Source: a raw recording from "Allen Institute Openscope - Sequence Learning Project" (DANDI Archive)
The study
Head-fixed mice on a running wheel passively watch three 2 s natural movie clips (A, B, C: greyscale footage of mice and their surroundings) while two-photon microscopy images four visual cortical areas, at two depths each. Random-order sessions come before and after training sessions, in which A-B-C repeats for 50 min, followed by 20 min of random order.

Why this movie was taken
It is one recording of many, not chosen for what it shows, and may be uneventful. It covers repeats 207-217 of 500, 21 min into a training session with no earlier one on record. Male mouse 680787, 100 days old, Cux2-CreERT2;Camk2a-tTA;Ai93(TITL-GCaMP6f); posteromedial visual cortex (PM), 169 µm deep. GCaMP6f in upper-layer excitatory neurons brightens when a cell fires. Left: fluorescence; right: same field as dF/F against each pixel's clip median, 0% black to +31% white. Flickering speckle is noise. 142 frames, about 0.42 s apart (4 raw frames averaged), 0-59.26 s; pixels 1.21 µm. Motion-corrected, cropped, shrunk and smoothed; fixed contrast. Clips run back to back: A begins at 0.8 s, B at 2.8, C at 4.8, repeating about every 6 s. The mouse runs throughout, at 27-43 cm/s (3 s means).

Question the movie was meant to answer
Which cells change in brightness, when, and is there any relation to the repeating clips?

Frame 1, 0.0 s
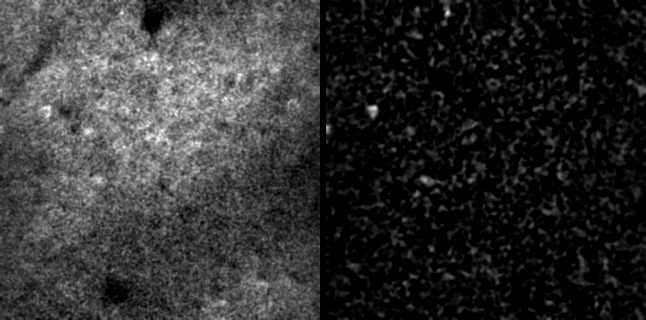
The tissue is layer 2/3 of posteromedial visual cortex (PM), a higher visual area that receives input from primary visual cortex and from other cortical and thalamic sources. Its Cux2-lineage excitatory neurons carry GCaMP6f. Spikes open voltage-gated calcium channels, calcium binds the sensor, and the cell brightens within a fraction of a second, then fades over roughly a second, so each flash reports recent firing, probably a burst. Much of the diffuse baseline glow comes from neuropil, the mesh of labelled dendrites and axons around the cell bodies, while the dark gaps and streak are probably blood vessels, which lack sensor and shade tissue beneath them.

The recording asks whether particular neurons fire at a fixed point in the A-B-C cycle. Running, known to alter the gain of visual cortex, may also drive or modulate cells.

At this moment, late in clip C, the population is mostly quiet, as expected of sparsely firing upper-layer cells. One compact cell body near a small dark gap stands clearly above its own median, so it has probably just fired. A second source at the field's edge and a weaker, elongated patch lower down may also be active. One frame cannot link any of them to clip C.

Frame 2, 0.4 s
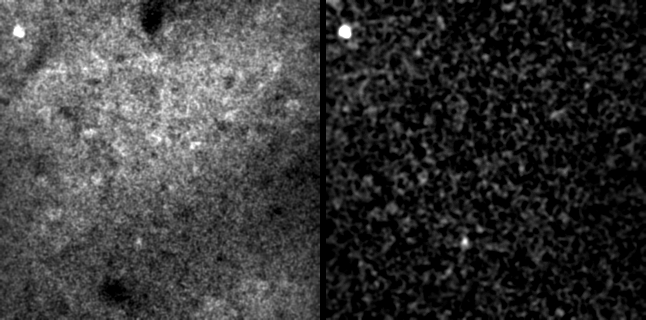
A different neuron has just fired hard, while the cell active a moment ago is fading. The new cell, beside the dark streak that is probably a vessel, was indistinguishable from background in the previous frame. It is now the brightest object in the field, about 40% above its median and at the top of the dF/F scale. So abrupt a calcium rise, filling a compact, soma-sized spot, points to a burst of spikes. A smaller source well away from it also brightens, perhaps a small part of a cell or a process crossing the plane.

The first cell has fallen from about 21% to 9% above its median within 0.4 s, and the weak elongated patch has dimmed only slightly. The first cell has probably stopped firing, leaving GCaMP6f to follow its calcium down. The diffuse glow has risen by about 2% across the field, probably from neuropil activity.

Clip A has not started, so this burst cannot be a response to its onset. Late clip C content, anticipation of A, or activity unrelated to the movie all remain possible until later cycles.

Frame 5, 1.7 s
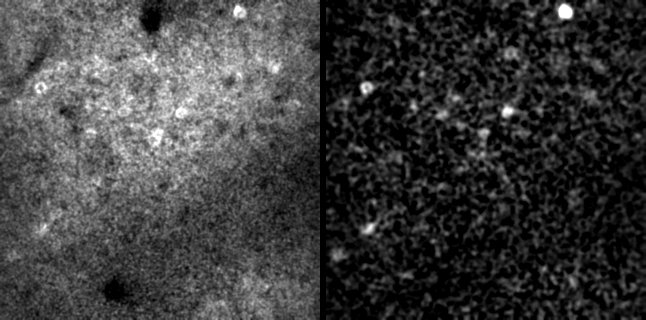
Roughly 0.9 s into clip A, several scattered neurons become active almost together. One near the field's edge goes from background to about 50% above its median by 1.7 s, so its burst fell within the last half second; the source lit at 1.3 s is a separate one about 40 µm away. A neuron below the probable vessel streak, another amid the bright neuropil and one in the dimmer tissue brighten more weakly, with fainter sources low in the field and at the neuropil's edge. The one below the streak forms a ring because the sensor fills cytoplasm but is largely excluded from the nucleus, which identifies it as a cell body.

The cell that flashed before clip A has lost half its signal by 0.8 s and is at baseline by 1.3 s, so its burst was brief.

Most of this group is silent in the first half second of A, so mid-clip content is a likelier drive than onset. The ringed cell is the exception: it was already lit as A began, faded, and is now lit again. Shared arousal or running drive could also synchronise the group. The same cells returning near 7.7 s would favour the clip.

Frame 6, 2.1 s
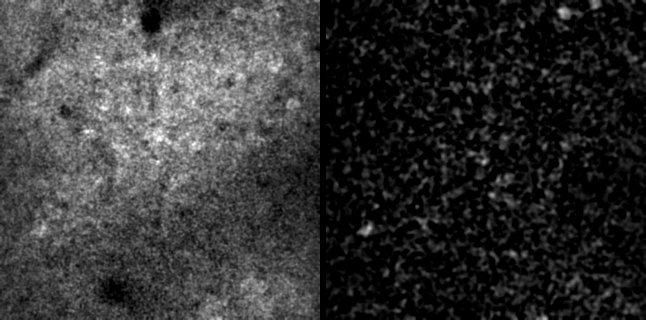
The neurons lit in mid clip A fade together, about 1.3 s into the clip and before B begins, so their firing has probably stopped. The ringed cell below the vessel streak and the one in the bright neuropil are at their medians within 0.4 s, because they were weak to begin with. The strong edge cell keeps about a third of its signal. The neuron in the dimmer tissue keeps most of its signal, so it may still be firing.

Calcium clearance can account for this. A typical strong flash in this movie keeps only about a third of its brightness after 0.4 s, which would sink the weaker cells into the noise. The tissue pattern matches the rest of the recording as well as usual, so nothing here demands that running moved the brain out of the imaging plane.

The diffuse glow falls by about 2% at the same time, so neuropil activity probably wanes too. The cells' shared timing at 1.7 s therefore remains good evidence for shared firing, with its cause, clip or state, still open.

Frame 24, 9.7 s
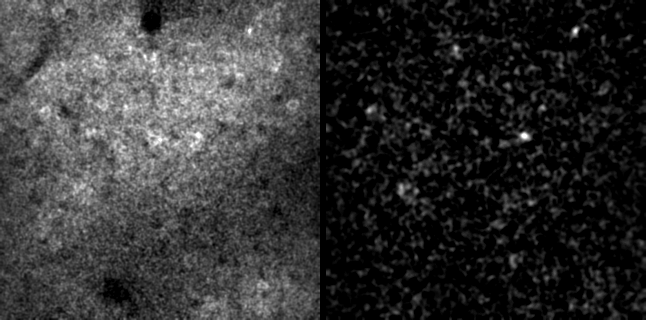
Two neurons now repeat at their earlier points in C. The source at the field's side edge, lit 1.2 s into C at 0.0 s, reaches about 36% at 5.9 s, 1.1 s into the next C. The soma above the vessel streak then saturates at 6.3-6.7 s, 1.5-1.9 s into C, as it did 1.6 s into the previous one. Two passes hint at a drive from C's content.

Other firing is less selective. A small source in the upper neuropil, perhaps a process or a sliver of soma, lights 1.1 s into C (5.9 s) and again 0.9 s into B (9.7 s), so features in both clips may drive it. A cell in the bright corner patch is lit late in B (4.6 s) and again in C, so C's onset did not start its activity. Late in the second A (8.4 s) a compact soma bursts, and a cell near the opposite edge bursts as A gives way to B (8.8 s).

The mid-A group returns only in part at 7.6 s. The two faint members, low in the field and at the neuropil's edge, light again, one more strongly than before, but its brighter cells stay silent.

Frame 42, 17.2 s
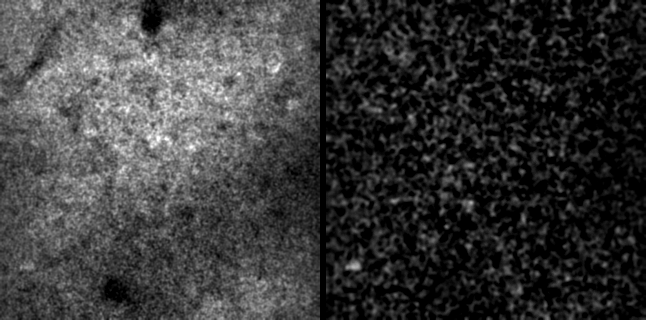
Several neurons now return at a set point in the movie. The soma above the vessel streak reaches about 45% at 12.6 s, 1.8 s into C, the third C running in which it has fired late. It also fires as B gives way to C (10.9 s), so late C is not its only drive. The small source near the top of the field lights in B (9.7 s), in C (12.2 s) and weakly in the next B (16.0 s), as a neuron sensitive to features in both clips would.

The mid-A cell low in the field fires again 1.0 s into A (13.9 s), its third A running, without the group's brighter cells. The cell near the far side edge that burst at the first A-B change brightens at the next (14.7 s). A soma well below the streak saturates 0.7 s into B (15.6 s), where it glowed weakly two Bs earlier (3.4 s).

A cell at the lower edge fires strongly early in C (11.3-11.8 s) and begins to brighten early in the next C (17.2 s). Others fire once so far, including one cut by the top edge late in B (10.1 s).

The diffuse dF/F background is low at 13.4 s and higher by 17.2 s, probably from neuropil activity.

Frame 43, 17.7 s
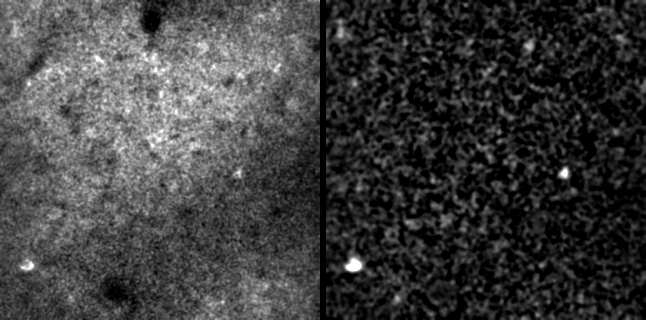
Two neurons now fire strongly about 0.8 s into C, while most of the population stays quiet. The cell at the lower edge, already glowing at 17.2 s, reaches about 54% above its median and stands out as a small, partly ringed spot in raw fluorescence, so it is probably a cell body. This two-step rise suggests that firing began by early C and then intensified, adding calcium faster than the cell cleared it.

A second compact source, in the dimmer tissue, goes from background to about 32% within 0.4 s, so its burst probably started later. It was weakly lit 1.4 s into the previous C. A few other sources brighten only weakly.

The lower-edge cell becomes a good candidate for a C response, because it fired strongly over the same half second of the previous C (11.3-11.8 s), though not visibly in the C before that. Shared drive or chance remains possible; a return near 23.7 s would support the link.

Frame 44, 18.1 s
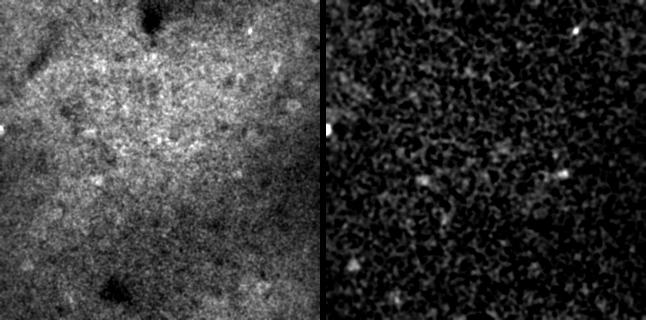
Activity passes to other neurons within 0.4 s, about 1.2 s into C. The lower-edge cell drops from about 54% to 16%, roughly the third that calcium clearance normally leaves after 0.4 s in these cells, so its strong firing has probably ended. The second source, in the dimmer tissue, dims less and may still be firing.

Meanwhile a source cut by the field's side edge jumps to about 47% and a compact source near the top lights up, both also clear in raw fluorescence. Neither is new to this moment of the movie: the side-edge source was lit 1.2, 1.1 and 1.4 s into the three earlier Cs, and the top source in the last two of them. A soma-sized source in the mid-field neuropil brightens more weakly.

Different cells thus peak at different points in C, and at least two keep the order they had in earlier passes. That favours staggered responses to the clip's content over independent firing, although response size varies widely from pass to pass.

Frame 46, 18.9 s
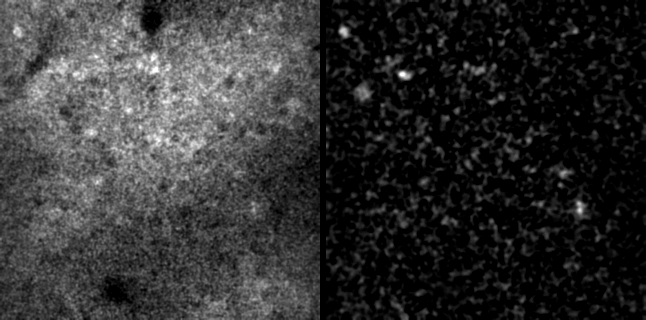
Strong firing passes to the soma above the probable vessel streak as C ends. At 18.5 s, about 1.6 s into the clip, it jumps from near background to about 43% and dominates raw fluorescence, so it probably fired a burst. By 18.9 s it has lost half of that, as expected when spiking stops and calcium clears. It is the same soma that fired late in each of the three earlier Cs (0.4, 6.3 and 12.6 s), so its link to late C is now strong. The cell in the dimmer tissue, already lit, brightens again at 18.5 s, suggesting a second bout of spikes, and then fades. The side-edge cell fades away in two steps.

As A begins, new sources light in the upper neuropil and dimmer tissue, and a soma below the upper dark gap starts to glow. A broader, weaker patch below the streak coincides with the ringed cell seen at 0.8 and 1.7 s, so it is probably that soma firing weakly again at the C-A change, as at 0.8 s. These signals appear at the boundary itself, so late-C content could drive them as well as A.

A repeat of the streak cell near 24.5 s would test its phase again.

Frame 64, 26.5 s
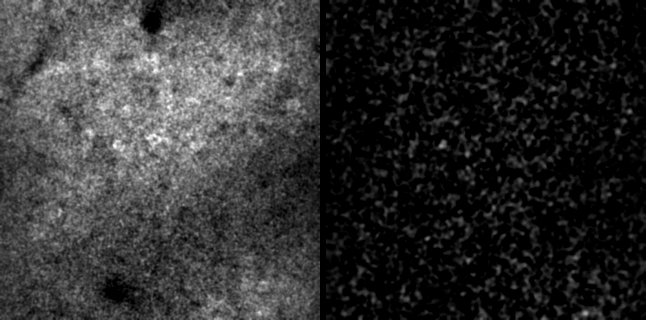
The same neurons return at their own points in the movie, each for less than a second. In mid A (19.8 s) the low-field cell and the one at the neuropil's edge light again. A cell bordering the dimmer tissue bursts at the A-B change (21.0 s). The soma well below the streak then saturates 1.0 s into B (21.9 s), as in the previous B, so a mid-B response becomes likely. Border sources and a higher diffuse dF/F accompany early B, probably with neuropil activity.

In C the predicted order repeats. The lower-edge cell reaches about 42% at 23.5 s, 0.6 s into the clip, and is still at 20% at 24.0 s while the side-edge cell glows. The soma above the streak saturates at 24.4 s, 1.5 s into C, with the cell bordering the dimmer tissue. This is the fifth late C out of five for the streak cell, which makes chance an unlikely explanation.

A soma just below the upper dark gap glows 0.3 s into A (25.2 s), as it began to at the previous A. The low-field mid-A cell then reaches about 30% (25.6 s). By 26.5 s the population is nearly quiet, with only a ringed soma in mid-neuropil fading from its own mid-A firing.

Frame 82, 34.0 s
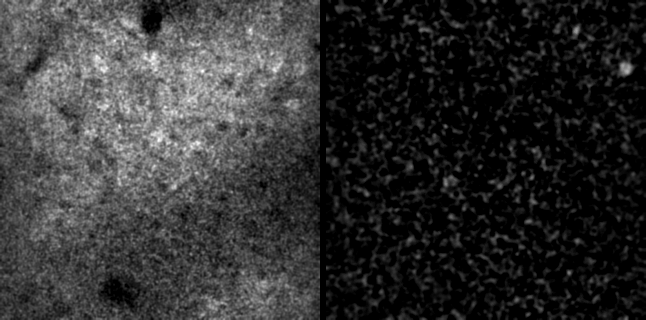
Mid-B and C responses recur, with varying strength. At 27.7 s, 0.8 s into B, the soma well below the vessel streak saturates and dominates raw fluorescence, its third B in a row after 15.6 and 21.9 s. An elongated source beside the upper dark gap and a ringed soma bordering the dimmer tissue are also active; the latter also fired around the previous early B. All are dark by 29.0 s, as calcium clears.

Through C, the lower-edge cell (29.4 s), the side-edge cell and one cut by the top edge (29.8 s), then the soma above the streak (30.3 s) light in the order of earlier passes. The streak cell manages only about 20% this time, half its usual size, so timing is kept while response strength changes. The ringed cell below the streak lights as A is about to begin (30.7 s), and a corner source bursts across the C-A change.

A is quieter. The mid-A cell at the neuropil's edge glows (31.5-31.9 s), but the low-field one and the below-gap soma stay silent. At the A-B change (32.8 s) the cell near the far side edge saturates, as at 8.8 s. The weaker glow by 34.0 s is slightly displaced from it, so it is probably a neighbour rather than its fading tail.

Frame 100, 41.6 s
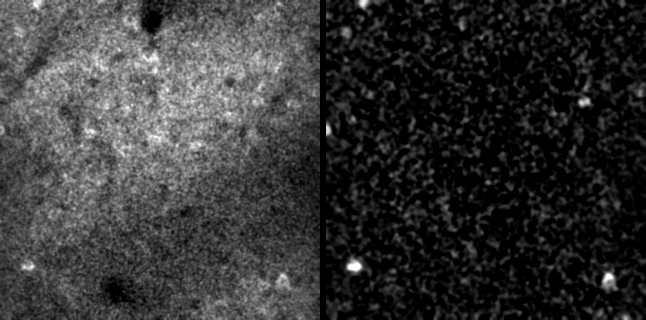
Firing follows the movie closely through this cycle. Two somas in the bright neuropil saturate 0.4-0.8 s into C (35.3-35.7 s); one is the gap soma lit at the start of the recording. The lower-edge cell barely responds this time. The small source in the upper neuropil, lit in mid B (34.0 s), lights again in C (36.1 s) and in the next B (39.9 s), consistent with features shared by both clips. The soma above the vessel streak then bursts at 36.6 s, 1.7 s into C, its seventh late C out of seven.

As A begins (37.0 s), the soma below the upper dark gap brightens and stays lit for over a second, which needs continued spiking, given how fast calcium clears here. The ringed cell below the streak lights with it. Several scattered sources fire together 0.9 s into A (37.8 s), and three were in the 1.7 s group: the low-field cell, the neuropil-edge cell and the one in the dimmer tissue. So that group has partly reassembled at its original phase.

The soma well below the streak fires 0.6 s into B (39.5 s). At 41.6 s, 0.7 s into C, the lower-edge cell returns strongly beside a second lower-field soma. A source at the top edge was already glowing in B, so C cannot have started it.

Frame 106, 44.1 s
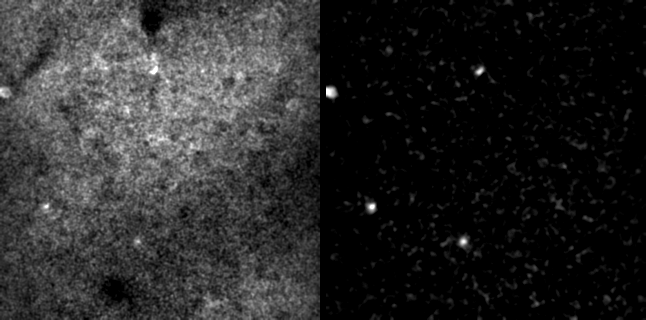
C again plays out as a relay. After the lower-edge cell fades, the side-edge cell peaks at about 50% (42.0 s, 1.1 s into C), and the soma above the probable vessel streak saturates 1.5 s into C (42.4 s) with the one bordering the dimmer tissue. The streak cell has now fired late in all eight Cs, so late-C content very probably drives it. Both are nearly dark 0.4 s later.

As A begins (42.9 s), a broad glow lies over the ringed cell below the streak. This soma has lit at most C-A changes, including 0.8, 18.9, 30.7 and 37.0 s, so it appears tied to that boundary more than to mid A. The soma below the upper dark gap lights 0.4 s into A, as in the previous A, which supports an early-A response.

It and a lower-field source dim at 43.7 s and brighten again at 44.1 s. The tissue pattern is unchanged at that moment, so separate bouts of spikes are likelier than axial movement, although a small shift cannot be excluded. Meanwhile the low-field mid-A cell fires on schedule at 43.7 s. By 44.1 s a cell cut by the field's border near the streak has probably burst.

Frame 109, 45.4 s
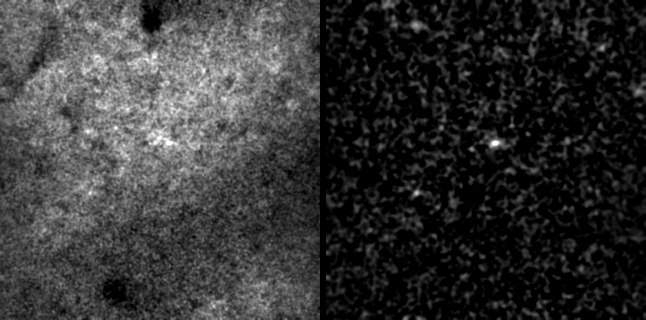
The four sources lit in late A go dark together, about 1.7 s into the clip. Their calcium has probably just cleared: they were only 15-35% above their medians, and these cells normally keep about a third of a flash after 0.4 s, which would sink most of them into the noise. The tissue pattern varies no more than usual, so an axial shift of the brain is possible but not shown.

The cell near the far side edge lights before B begins (44.6 s) and remains lit at 45.0 s. It burst around the A-B change at 8.8, 14.7 and 32.8 s as well, so the end of A, rather than B's onset, probably drives it. A source toward the dimmer tissue appears as B starts and persists, faintly, at 45.4 s, so an onset response is possible. By then, 0.5 s into B, a compact source in the bright mid-field neuropil has brightened abruptly, probably from a burst.

Diffuse dF/F also climbs, as at 21.4 s, the same phase of an earlier B. That is probably neuropil activity, though whether early B drives it is not clear from two passes.

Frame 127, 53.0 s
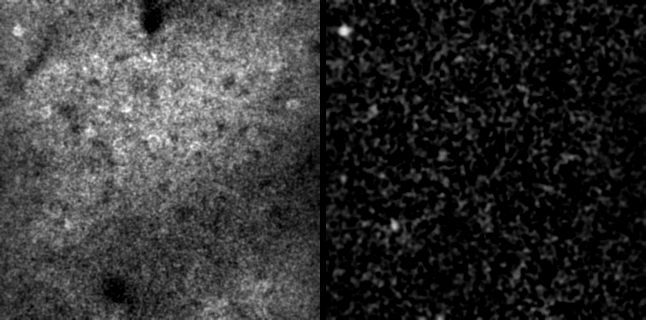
A whole cycle now repeats with most of the familiar neurons at their familiar phases. The soma well below the vessel streak saturates 0.9 s into B (45.8 s), stays bright for another 0.4 s, and saturates again 0.8 s into the next B (51.7 s), probably in response to mid-B content. Two compact somas in bright neuropil brighten as B ends (46.7 s); they are not the pair that fired early in C at 35.3 s.

In C, the lower-edge cell leads at 47.5 s (0.6 s into the clip), and the soma above the streak and the one bordering the dimmer tissue follow at 48.3 s (1.4 s). At 49.2 s, 0.3 s into A, the soma just below the upper dark gap bursts, its third A running, and it flares again at 50.0 s. The mid-A cell at the neuropil's edge is weakly active, while the low-field one is silent, so even linked cells skip passes. The far-side cell then reaches about 50% as A gives way to B (50.9 s).

By 53.0 s the soma above the streak has fired only 0.1 s into C, well before its usual phase, as it did at an earlier B-C change (10.9 s). Its late-C preference is therefore strong but not exclusive.

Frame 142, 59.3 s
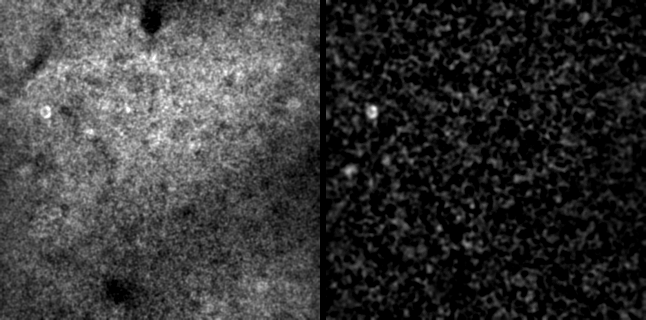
The C-to-A sequence runs once more. The soma above the streak stays lit from the B-C change to late C, about 26-41% above its median and brightest at 54.6 s, 1.7 s into the clip. Calcium here clears within a second, so it must have kept spiking. It has now fired late in all ten Cs. The lower-edge and gap somas fire early in the same C.

At 55.1 s, 0.2 s into A, the soma just below the upper dark gap saturates, its fourth A in a row. It is still bright at 56.3 s, too long for clearance alone, so firing continued. A broad glow over the ringed cell below the streak returns at the C-A change, and at 55.9 s two members of the mid-A group light again. A soma bordering the dimmer tissue then bursts just before B (56.7 s), as around the A-B change at 21.0 s.

The soma well below the streak stays silent in this B, after firing in eight of the nine earlier Bs, so even a reliable cell skips a pass. The ringed soma lit at 59.3 s, 0.4 s into C, is the gap soma, about 40 µm away, so it does not weaken that B preference. Overall, each flash is brief and few cells are lit at once, but many keep a preferred point in the repeating movie.

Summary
Layer 2/3 excitatory neurons of PM fire sparsely here, and GCaMP6f turns each burst into a flash because spikes admit calcium faster than the cell clears it. On average about three sources stand out at once. A flash typically keeps a third of its brightness after 0.4 s and a tenth after 0.8 s.

The flashes are not a random turn-taking. In C, a lower-edge cell fires first, a side-edge cell about half a second later, and a soma above the vessel streak near the end (17.7, 18.1 and 18.5 s, for example). A ringed cell below the streak often lights at the C-A change, a soma below the upper dark gap early in A, scattered cells in mid A, a far-side cell at the A-B change, and a soma well below the streak in mid B. Sizes vary greatly and passes are skipped, so the relay is probabilistic. In V1, responses to repeated natural movies likewise kept their timing while changing in gain, across weeks [PMC8397750].

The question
Yes, many cells are related to the repeating clips. Of 75 sources that flashed strongly, about 33 kept a preferred time in the 6 s cycle, where fewer than one would be expected by chance, and none did so when the recording was divided at wrong periods. The clearest are:
- the soma above the streak, late in C (ten of ten passes, though it also fires at some B-C changes);
- the soma well below the streak, mid B (eight of ten);
- the lower-edge cell, 0.5-0.9 s into C (eight of nine);
- the side-edge cell, about 1.1 s into C (nine of ten);
- the ringed cell at the C-A change (eight of ten, some weak).

The below-gap soma is less regular (six of ten As, including the last four), and the mid-A group returns only in part. Many other sources show no locking that can be detected in ten passes. The mouse ran throughout, so running may set response size, but it is unlikely to time different cells to different moments of the clips.

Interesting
1. Content or learned order? Locking to a fixed sequence cannot tell these apart. In this mouse's random-order recording four days earlier, a cell at the mid-B soma's position fired in 10 of 13 Bs but only 1 of 8 As and 1 of 6 Cs, and one at the ringed cell's position fired in 5 of 6 Cs, whatever followed. Those two therefore probably follow clip content and did not need the sequence (moderate confidence). The soma above the streak is less clear, since it fired there in some Bs as well as Cs. Test by tracking the same cells through random sessions before and after training.

2. One soma, several states. The gap soma fires mostly early in C (11.3, 35.3, 53.4 and 59.3 s) but also in B. In the random-order recording, a cell at its position fired in both grey-screen presentations as well as in some Bs and Cs. It may signal the end of a stimulus or internal state. Confidence is low with two grey trials; more grey presentations with pupil size would test it.

3. The next day, while the mouse stood still, the same field was recorded and most of these cells were nearly silent. The streak cell fired in only three late Cs. Standing still, further repetition of the sequence, or a slightly different plane could each explain this. Simple gain from running is not an obvious answer, since activity in PM often falls with running speed during visual stimulation [PMC8967903]. Comparing running and resting periods within one session would separate these.

